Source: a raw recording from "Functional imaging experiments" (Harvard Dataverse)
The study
The authors image one mushroom body output neuron type per fly (MBON03, MBON04 or MBON22) in 27 tethered Drosophila, each over five 5-min trials. Labels are inferred to mean single-housed, group-housed, or single-housed with no second fly introduced.

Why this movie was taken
It is the first, control trial of a single-housed adult female never given a second fly (inferred from the file label), 10 min after mounting. She is head-fixed on an air-supported ball; walking is not shown and there is no timed stimulus. MBON04 neurites (MBON-beta'2mp-bilateral) express GCaMP6s and tdTomato. One two-photon plane appears in three panels. Top, green: GCaMP6s (calcium). Middle: GCaMP6s dF/F, black (0 or less) to pale yellow (1.5 or more); F0 is each pixel's 20th percentile, with dim pixels damped. Bottom, magenta: tdTomato, calcium-insensitive. 300 frames, 1.00 s apart, 0 to 300.6 s from scan start, each averaging 8 raw frames; 0.311 µm/pixel, orientation unknown. Aligned on tdTomato and smoothed; exposed edges filled by reflection. Focal drift, deformation and bleaching are uncorrected, so changes shared with tdTomato may not be calcium. The authors excluded the first minute because of a possible effect of scan onset.

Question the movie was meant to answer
Does calcium in MBON04 neurites change over five minutes in a fly that is alone, and if so when and where?

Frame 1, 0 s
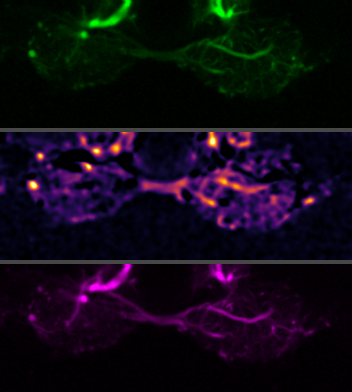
MBON04 is a mushroom body output neuron type, and here its processes fill an arbor on each side of the brain, joined by a slender bundle that probably crosses the midline. Thick neurites enter at the top of the plane, and fine, beaded branches spread from them. In other work, MBON04 is glutamatergic, with sparse dendrites in the β'2mp compartment, where Kenyon cells meet dopamine neurons, and dense axons in both hemispheres (PMC4273437). The full bilateral arbors are therefore probably mostly axonal, although this plane alone does not separate dendrite from axon. Depolarization admits calcium through voltage-gated channels, so GCaMP6s reports activity integrated over about a second or more, not single spikes. With no second fly or timed stimulus, the trial probes spontaneous or internal-state-driven activity.

At scan start, the midline bundle and the long branch of one arbor look well above their own low baseline, while the opposite arbor looks weaker. Most of that contrast is not calcium, because tdTomato is also brightest in the bundle. Relative to tdTomato, the bundle and long branch are only about 10-15% above their quiet level, and both arbors about 20%. Starting calcium is therefore modest and similar on the two sides. Isolated peaks beside zero patches along the thick neurites and at beads more likely reflect a different focus or position than local calcium signals.

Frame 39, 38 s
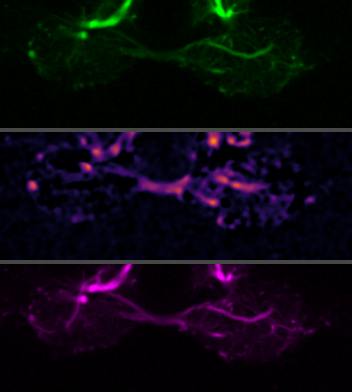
MBON04 calcium jumps just after scan onset, on both sides, then declines with one rebound. Relative to tdTomato, both arbors climb to nearly 50% above their quiet level within 2 s. The bundle rises more slowly, to about 70% near 9 s. The two arbors rise about equally, so the stronger look of one side is mainly its own brighter tdTomato at this time. Calcium falls to about 20% in the arbors by 21 s, recovers to more than 30% on both sides at 27 s, and is near baseline in the arbors by 36-38 s. The bundle and long branch then still stand 15-20% above theirs.

The thick neurites stay within about 5% during the jump, so a direct effect of light on the indicator is unlikely. The same fly's four later trials also begin with a rise in the first few seconds, so scan onset, through light, sound or arousal, probably drives it. The 27 s rebound has no such timing and suggests renewed excitation. Bundle and long branch lag the arbors by a second or two, perhaps because calcium clears more slowly from thicker processes.

At 13 and 25 s, isolated peaks weaken and zero patches fill in, then the old pattern returns, suggesting tissue shifts. The bundle's apparent dip at 13 s is shared with tdTomato and is not a separate calcium event.

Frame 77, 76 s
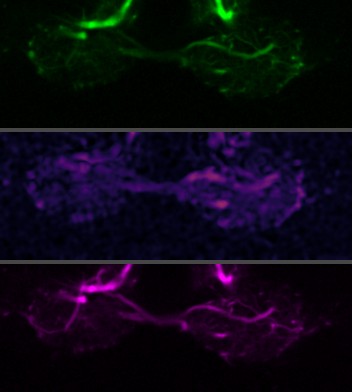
MBON04 produces another brief calcium rise, again across both sides. Both arbors start up at about 41-43 s, peak at 43-44 s and are back near baseline by 50 s. The midline bundle and long branch follow a second or two later and fade by about 52 s, so the whole event lasts roughly 8-10 s. tdTomato shows no comparable brightening, and the pattern of peaks and zero patches is the same at 38 and 44 s, so a renewed calcium influx is more likely than a focus change. This rise comes well after scan onset, so onset alone does not explain it. Dim stray light steps up in both labels at about 40 s, just before it, so a change in illumination or in the fly's posture may be connected. Fluctuating Kenyon cell drive or arousal, perhaps linked to walking, could also cause it.

Afterwards the arbors stay near baseline while the bundle and long branch stay some 10-20% above theirs, with small ups and downs that are no clear events. At 76 s the bundle looks lower while fine branches on both sides look diffusely raised. However, tdTomato is also fainter in the bundle, the arbor outlines have shifted and the background is brighter, so a calcium shift from bundle to arbors cannot be inferred.

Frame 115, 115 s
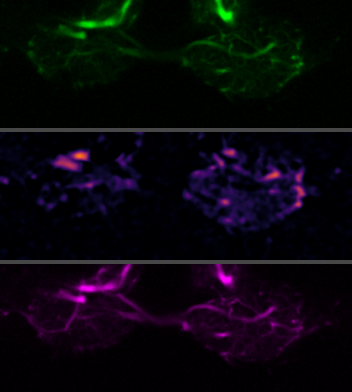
MBON04 makes a new, sustained calcium rise in both arbors from about 89 s, then returns to low calcium by 112-115 s. After a small rise at 79-82 s, the arbors are near baseline at 87 s. By 90 s they stand 20-26% above their quiet level relative to tdTomato, and the curved fine branch of the initially weaker arbor about 35%, reaching about 50% near 100 s. tdTomato in these branches changes little, so calcium influx is the best explanation. The signal falls in the curved branch and its arbor at 109-112 s. The bundle and long branch rise less, from about 15 to 25%, on top of their existing elevation.

The plateau lasts about 20 s, far longer than one GCaMP6s decay, so drive must have persisted. Kenyon cell or arousal-related input is a plausible source. Stray light drops in both labels at 86-88 s, just before the rise, so a change in illumination or posture may be linked to it.

At 115 s the bundle seems to vanish from GCaMP6s, but tdTomato there is also about a quarter dimmer than at 109 s and their ratio barely falls. This is mostly a depth shift, which also explains the isolated peaks at the thick neurites and at the opposite arbor's rim.

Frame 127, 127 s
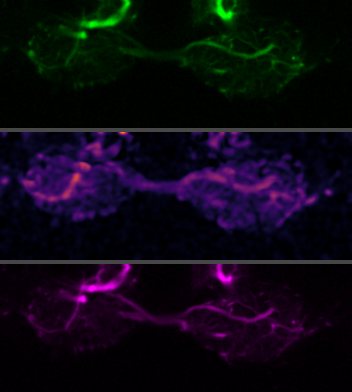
MBON04 ends its low-calcium phase and enters a raised state across both arbors and the midline bundle. Through 117-118 s the signal is low, while the strengthening isolated peaks and zero patches reflect tissue displacement. From 119 s both arbors climb. The initially stronger arbor reaches about 28% above its quiet level, relative to tdTomato, at 121 s and stays there. The weaker arbor reaches about 35% at 123 s, and its curved fine branch rises from about 10% at 117 s to more than 80% at 127 s. tdTomato in these branches is nearly constant, which favors renewed calcium influx over a focus effect.

The bundle's sudden appearance at 123 s is mostly refocusing, because tdTomato there brightens by more than half between 119 and 123 s. Its calcium climbs more slowly, from about 10% at 118 s to nearly 30% at 127 s. This lag is far too long for electrical spread and more likely reflects slower calcium build-up in the bundle.

The bilateral timing suggests shared excitation, probably from Kenyon cells or arousal-related input. Entry then roughly balances clearance in the arbors, giving a raised state that outlasts the 44 s rise.

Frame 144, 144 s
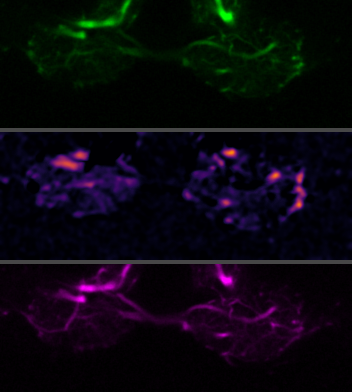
MBON04 leaves its raised state after a last peak at 128 s. Calcium drops fast at first: relative to tdTomato, both arbors lose roughly two fifths of their elevation within 2 s. It then falls more slowly to a low near 139 s. The clearest sign is the curved fine branch of the initially weaker arbor, which goes from about 90% above its quiet level to about 10%, while tdTomato still shows it. The descent is interrupted by a partial recovery at 133-135 s and a weak one at 140-142 s, both clearer in the weaker arbor than in the opposite one. Kenyon cell or arousal-related drive has probably waned in steps, letting pumps and exchangers outpace calcium entry.

The midline bundle is harder to see but follows a gentler course. It drops from view at 130 s, returns at 138 and 141 s, and drops again at 144 s, and each drop brings isolated peaks and straighter thick-neurite outlines in both labels. tdTomato in the bundle dims with it each time, so these reversals largely reflect tissue displacement, perhaps from body movements. Corrected for that, bundle calcium stays some 20-30% above its quiet level throughout.

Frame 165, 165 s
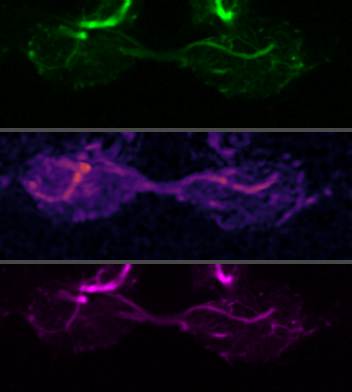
MBON04 holds low calcium for most of this interval, with one small rise, then jumps sharply at 162-163 s. The small rise peaks at 154 s: the curved fine branch climbs to about 40% above its quiet level relative to tdTomato, its arbor to about 27%, and both are back by 157 s. The opposite arbor hardly takes part. The bundle's brief reappearance at 158 s coincides with loss of the isolated peaks and with brighter tdTomato, so it largely reflects tissue displacement.

The large rise takes about one second. Between 162 and 163 s the curved branch goes from about 26 to 78%, its arbor from 17 to 45%, and the opposite arbor from 15 to 27%. The midline bundle follows to about 40% at 165 s. The 158 and 165 s frames show similar tissue positions and confirm the gain, since tdTomato in the arbors changes by only a few percent. Renewed calcium influx is the best explanation.

The bilateral onset suggests shared excitation, probably from Kenyon cells or arousal-related input. The rise is about twice as large in the initially weaker arbor even after scaling by tdTomato, so the two sides may not be driven equally. Whether the rise is brief or sustained is not yet clear.

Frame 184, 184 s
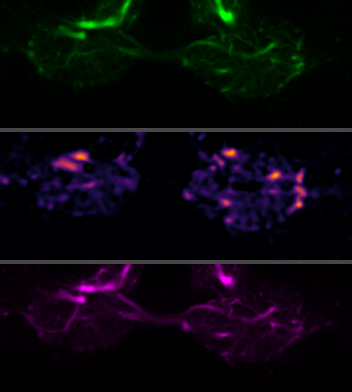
MBON04 holds the calcium rise for several seconds, then relaxes partway, mainly in one arbor. Through about 170 s the curved fine branch stays near 80% above its quiet level relative to tdTomato, and its arbor above 40%. By 172 s they have dropped to about 50 and 30%, and by 181-184 s to about 30 and 20%. The opposite arbor changes much less, staying near 15-25% throughout. The midline bundle remains near 40% until about 172 s and is still about 25% at 181-184 s. The whole neuron is therefore lower but not yet at baseline. tdTomato still shows the curved branch clearly at 184 s, so focus loss cannot explain the fall.

The decline outlasts the indicator's usual decay of a second or two, so excitation from Kenyon cells or arousal-related input probably wanes gradually rather than stopping abruptly. The unequal decline again suggests that the two sides are not driven identically.

The bundle's losses from view at 168, 178 and 184 s again come with isolated peaks and zero patches, favoring repeated tissue displacement rather than sudden calcium falls.

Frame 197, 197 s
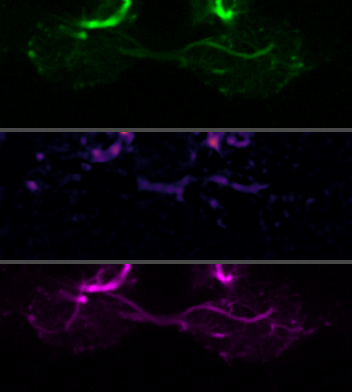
MBON04 keeps a weak calcium elevation through about 190 s, then falls close to baseline everywhere by 194-197 s. Until 190 s the arbors stand about 15-25% above their quiet level relative to tdTomato, the curved fine branch 35-40% and the midline bundle more than 20%. The weaker arbor halves within a second at 191 s. By 194 s both arbors are within about 5% of baseline, and the bundle and long branch have fallen below 10%. tdTomato shows the curved branch throughout, so focus loss is an unlikely cause.

The fall across both arbors, bundle and long branch within about 4 s suggests that shared excitatory drive, probably Kenyon cell or arousal-related, has ended and clearance now exceeds calcium entry. It also ends the modest bundle and long-branch elevation that had lasted since the early trial.

At 197 s the midline bundle and opposite long branch look slightly raised again. Thick-neurite outlines have shifted in both labels and tdTomato in the bundle is brighter than at 194 s, so this remnant is not clearly renewed activity. The peaks at 193 s again fit displacement.

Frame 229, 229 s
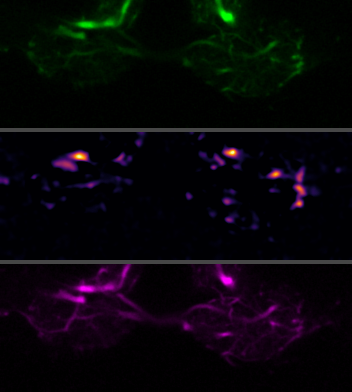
MBON04 stays in its low-calcium state, with no clear bilateral rise like those at 121–127 or 161–165 s. The best evidence is the curved fine branch: tdTomato shows it clearly at 229 s, yet GCaMP6s shows almost none of it, so focus loss does not explain the missing signal. Excitation from Kenyon cells or arousal-related input is probably weak, with little calcium entry beyond what clearance removes.

The slight elevation in the midline bundle and opposite long branch persists at 202 s but is nearly gone by 213 s, although tdTomato still shows both. A small calcium decline is possible, but tissue position also differs slightly.

The strong peaks at 208, 218 and 229 s again fit displacement: thick-neurite ends, rim processes and a horizontal fine branch stand out in both labels, and the 208 and 229 s patterns nearly match. At 218 s the weaker arbor also shows a diffuse patch, but the peaks are strongest then too, so a brief local calcium rise cannot be separated from greater displacement.

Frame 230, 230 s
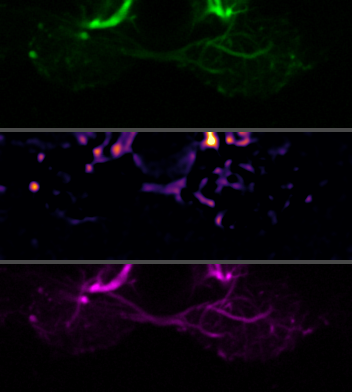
MBON04 probably remains in its low-calcium state while the brain moves abruptly under the microscope, within about one second. Thick-neurite ends change shape in both labels, the rim processes and horizontal fine branch that stood out at 229 s are lost, and rounded spots appear at the edge of the initially weaker arbor. tdTomato cannot report calcium, so a shift in depth must explain much of this. A body movement such as a leg, proboscis or gut contraction is a plausible cause, but none is visible here.

The midline bundle now stands above baseline in GCaMP6s, but it also brightens in tdTomato, so this is not clear evidence of calcium entry. Its neighbours argue against a shared rise: diffuse arbor signal stays near zero on both sides, and most of the opposite long branch shows little elevation although both labels show it sharply. A small calcium increase confined to the bundle cannot be excluded.

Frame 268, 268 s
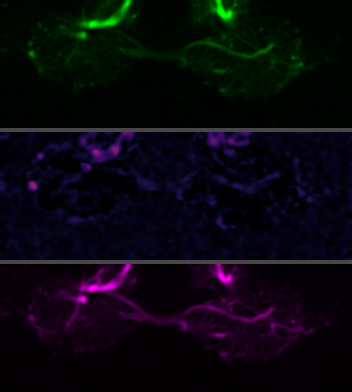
MBON04 stays in its low-calcium state through 256 s, then makes one small bilateral rise. At 236 s both arbors and the midline bundle are at baseline, although tdTomato shows their branches clearly. The bundle signal seen at 230 s is absent then, and reappears more weakly at 243 and 255 s together with the same thick-neurite and rim peaks. That recurrence favors repeated tissue displacement over bundle-specific calcium entry.

Around 257-258 s stray light steps up in both labels, including outside the neurites. After allowing for it, GCaMP6s relative to tdTomato lifts from slightly below the quiet level to 5-10% above it in both arbors, and peaks at 262 s at about 20% in the initially weaker arbor, 11% in the other and 33% in the curved fine branch. Tissue position at 262 s is similar to that at 236 s, so focus is not the cause. The bundle and long branch climb more slowly and are still about 10% up at 268 s, when the arbors have partly subsided. A weak, partly lasting pulse of Kenyon cell or arousal-related excitation is likely. Because it begins with the light step, a response to illumination or a posture change that alters both is possible.

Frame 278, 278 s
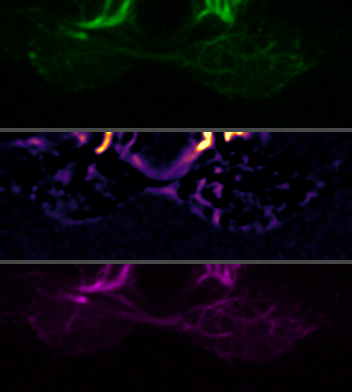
MBON04 remains close to its low-calcium state to 277 s, and the brain under the microscope moves more strongly than before. The arbors hold only about 5-10% above their quiet level relative to tdTomato at 268-271 s, and are back at baseline at 276-277 s. The midline bundle and long branch keep a slight elevation near 10%. The small rise at 262 s has thus faded in the arbors, and excitation from Kenyon cells or arousal-related input is probably weak again.

At 273 s, and more so at 278 s, the bundle and scattered branches look raised. Yet in both labels the thick neurites change outline and, at 278 s, separate into several processes, while looping fine branches replace part of the long branch's pattern. The arc beside the bundle brightens about equally in tdTomato and GCaMP6s, so it is dim tissue entering focus and not a calcium signal. A depth shift, perhaps from a proboscis, gut or leg movement, explains these patterns. Relative to tdTomato, GCaMP6s is somewhat higher at 278 s, but the tissue is so far displaced that a beginning calcium rise cannot yet be told from different branches coming into view.

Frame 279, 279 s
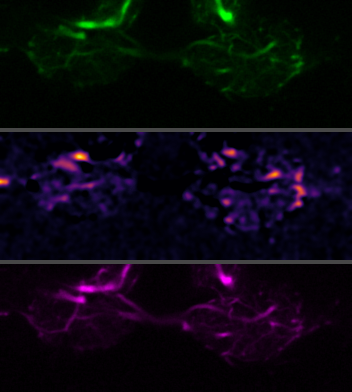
MBON04 calcium rises in both arbors as the brain swings back within about one second from the displaced position seen at 278 s. In both labels, the several separate thick-neurite processes give way to one or two bright, blunt-ended ones, the looping fine branches disappear and the long branch returns. The arc beside the midline bundle vanishes during the same jump, as expected for tissue passing through focus.

The tissue now nearly matches its position at 239 and 271 s, which separates calcium from focus. Compared with 239 s, tdTomato is within about 2% in the arbors, bundle and curved fine branch, whereas GCaMP6s is about a quarter brighter in both arbors and the bundle and half brighter in the curved branch. Compared with 271 s, both arbors are also clearly higher relative to tdTomato. The isolated rim peaks occur in all three positions and remain a displacement effect, and the bundle looks dark in the change map only because it is partly out of focus in both labels.

The bilateral gain suggests shared excitation, probably from Kenyon cells or arousal-related input. It coincides with the strongest movement of the trial, so a body movement, such as a struggle or proboscis, gut or leg contraction, may accompany a state change that activates MBON04. None is visible here.

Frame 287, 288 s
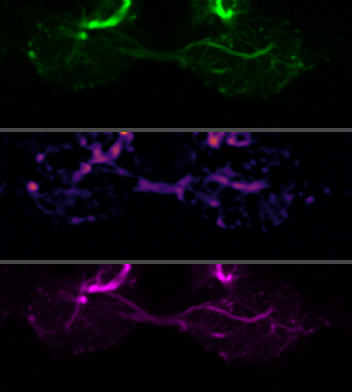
MBON04 stays in a raised calcium state while the brain settles into a different position. Relative to tdTomato, the arbors peak at 280 s, at about 35% above their quiet level in the initially weaker one and 24% in the other, then hold at about 20-35 and 20% through 288 s. The curved fine branch peaks near 60% and stays near 40-50%. The midline bundle and long branch climb more slowly, to about 30% by 286-288 s. Quiet frames with nearly the same tissue position give the same answer: tdTomato is unchanged, but GCaMP6s is about a third brighter in both arbors and the bundle.

In the change map the arbors look only faintly raised because stray light drops between 280 and 283 s and the labels are dimmer this late. The bundle's strengthening at 284 and 287-288 s, and weakening at 285 s, still follow tdTomato and the rounded spots at the weaker arbor's rim, so those short fluctuations are focus.

The lasting elevation in arbors, bundle and long branch suggests sustained, shared excitation, probably Kenyon cell or arousal-related. The slower bundle again fits slower calcium accumulation in that process.

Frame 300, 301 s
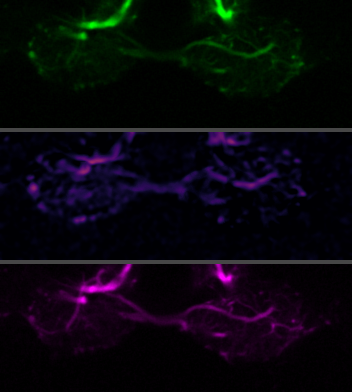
MBON04 ends the trial still in a raised calcium state, only slightly weaker than at 288 s. Relative to tdTomato, the initially weaker arbor stays about 20-30% above its quiet level, the other about 15-25%, and the bundle and long branch about 25-35%. The curved fine branch dips from about 45% to 20% at 292-294 s and recovers to about 45% at 297-298 s. The bundle's loss from view at 294 s is shared with dimmer tdTomato, and its return at 297 s comes with the same thick-neurite and rim peaks, so this alternation is tissue displacement over a steady elevation. At 301 s the weaker arbor is diffusely higher than at 292 s, when tissue position was similar, while the opposite arbor is not, so this last change is at most local.

Overall, this solitary fly's MBON04 shows bilateral rises at scan onset and near 27, 44, 90-110, 121-128, 163-190 and 279-301 s, with a small one near 262 s and a long quiet period from about 195 to 256 s. The late return shows that bleaching did not cause the quiet. Kenyon cell or arousal-related drive probably varied between active and quiet states, but one fly without a walking trace cannot identify the cause.

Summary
MBON04 collects Kenyon cell input and, in other work, has sparse β'2mp dendrites and dense glutamatergic axons in both hemispheres (PMC4273437), so the arbors seen here are probably mostly axonal. Depolarization opens calcium channels, pumps and exchangers clear the calcium, and GCaMP6s integrates the balance over a second or more.

Here, judged against tdTomato, calcium jumped in both arbors within 2 s of scan onset, rebounded at 27 s and was near baseline by 38 s. A rise lasting about 8-10 s followed near 44 s. Both arbors were raised again at 90-110 s and at 121-128 s, briefly near 154 s in one arbor, and from 163 s, relaxing until an abrupt fall at 190-194 s. The bundle and long branch stayed modestly raised through most of this time. MBON04 was then quiet to 256 s, rose weakly near 262 s, and entered a sustained bilateral raised state from 279 s to the end.

Shared Kenyon cell or arousal-related drive probably produced these rises. Repeated tissue displacement, strongest at 230 and 278-279 s, explains many apparent changes in the bundle.

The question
Yes, in this fly, apparently alone, MBON04 calcium changes without a timed stimulus, in both arbors together, with slower changes in the bundle and long branch. After the excluded first minute, frames at similar tissue positions show it: 127 against 197 s, 165 against 158 s, and 279 against 239 s. In the last pair tdTomato is equal within about 2%, while GCaMP6s is about a quarter higher in both arbors. The thick neurites stay nearly flat relative to tdTomato during the rises. The late quiet is not bleaching, since the ratio in the arbors had been near the same low level at 51-76 s and rose again at 279 s. The onset rise recurs at the start of this fly's four later trials, supporting the exclusion of the first minute.

What drives the changes is not shown, and one fly cannot show whether being alone matters.

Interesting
1. MBON04 seems to switch between active and quiet states. Rises start within one to a few seconds and last from about 8 s to more than 20 s, beyond usual GCaMP6s decay, so drive is probably sustained and linked to internal state. I am fairly sure of the states, not their cause. Simultaneous walking records and Kenyon cell silencing would test this.

2. MBON04's branches do not share one calcium time course. After scan onset the arbors peak at 2-3 s and the bundle near 9 s; the bundle and long branch stay raised when the arbors return to baseline at 51-76 s; and at 163 s one arbor rises about twice as much as the other. Slower clearance in thicker processes, or unequal drive to the left and right neurons, could explain this; confidence is moderate. Fast volumetric ratiometric imaging with single-cell labelling would separate these.

3. Brain movement may depend on state. Across this fly's five trials after the first minute, tissue moved more when MBON04 calcium was low, clearly in the first three trials and only weakly in the last two. Proboscis or gut contractions at rest are a guess. Yet the 279 s rise came with the largest displacement, and stray light stepped near several calcium changes (40, 87, 130, 257 and 280 s), perhaps as posture or illumination changed. Synchronized body video would test both; confidence is low.

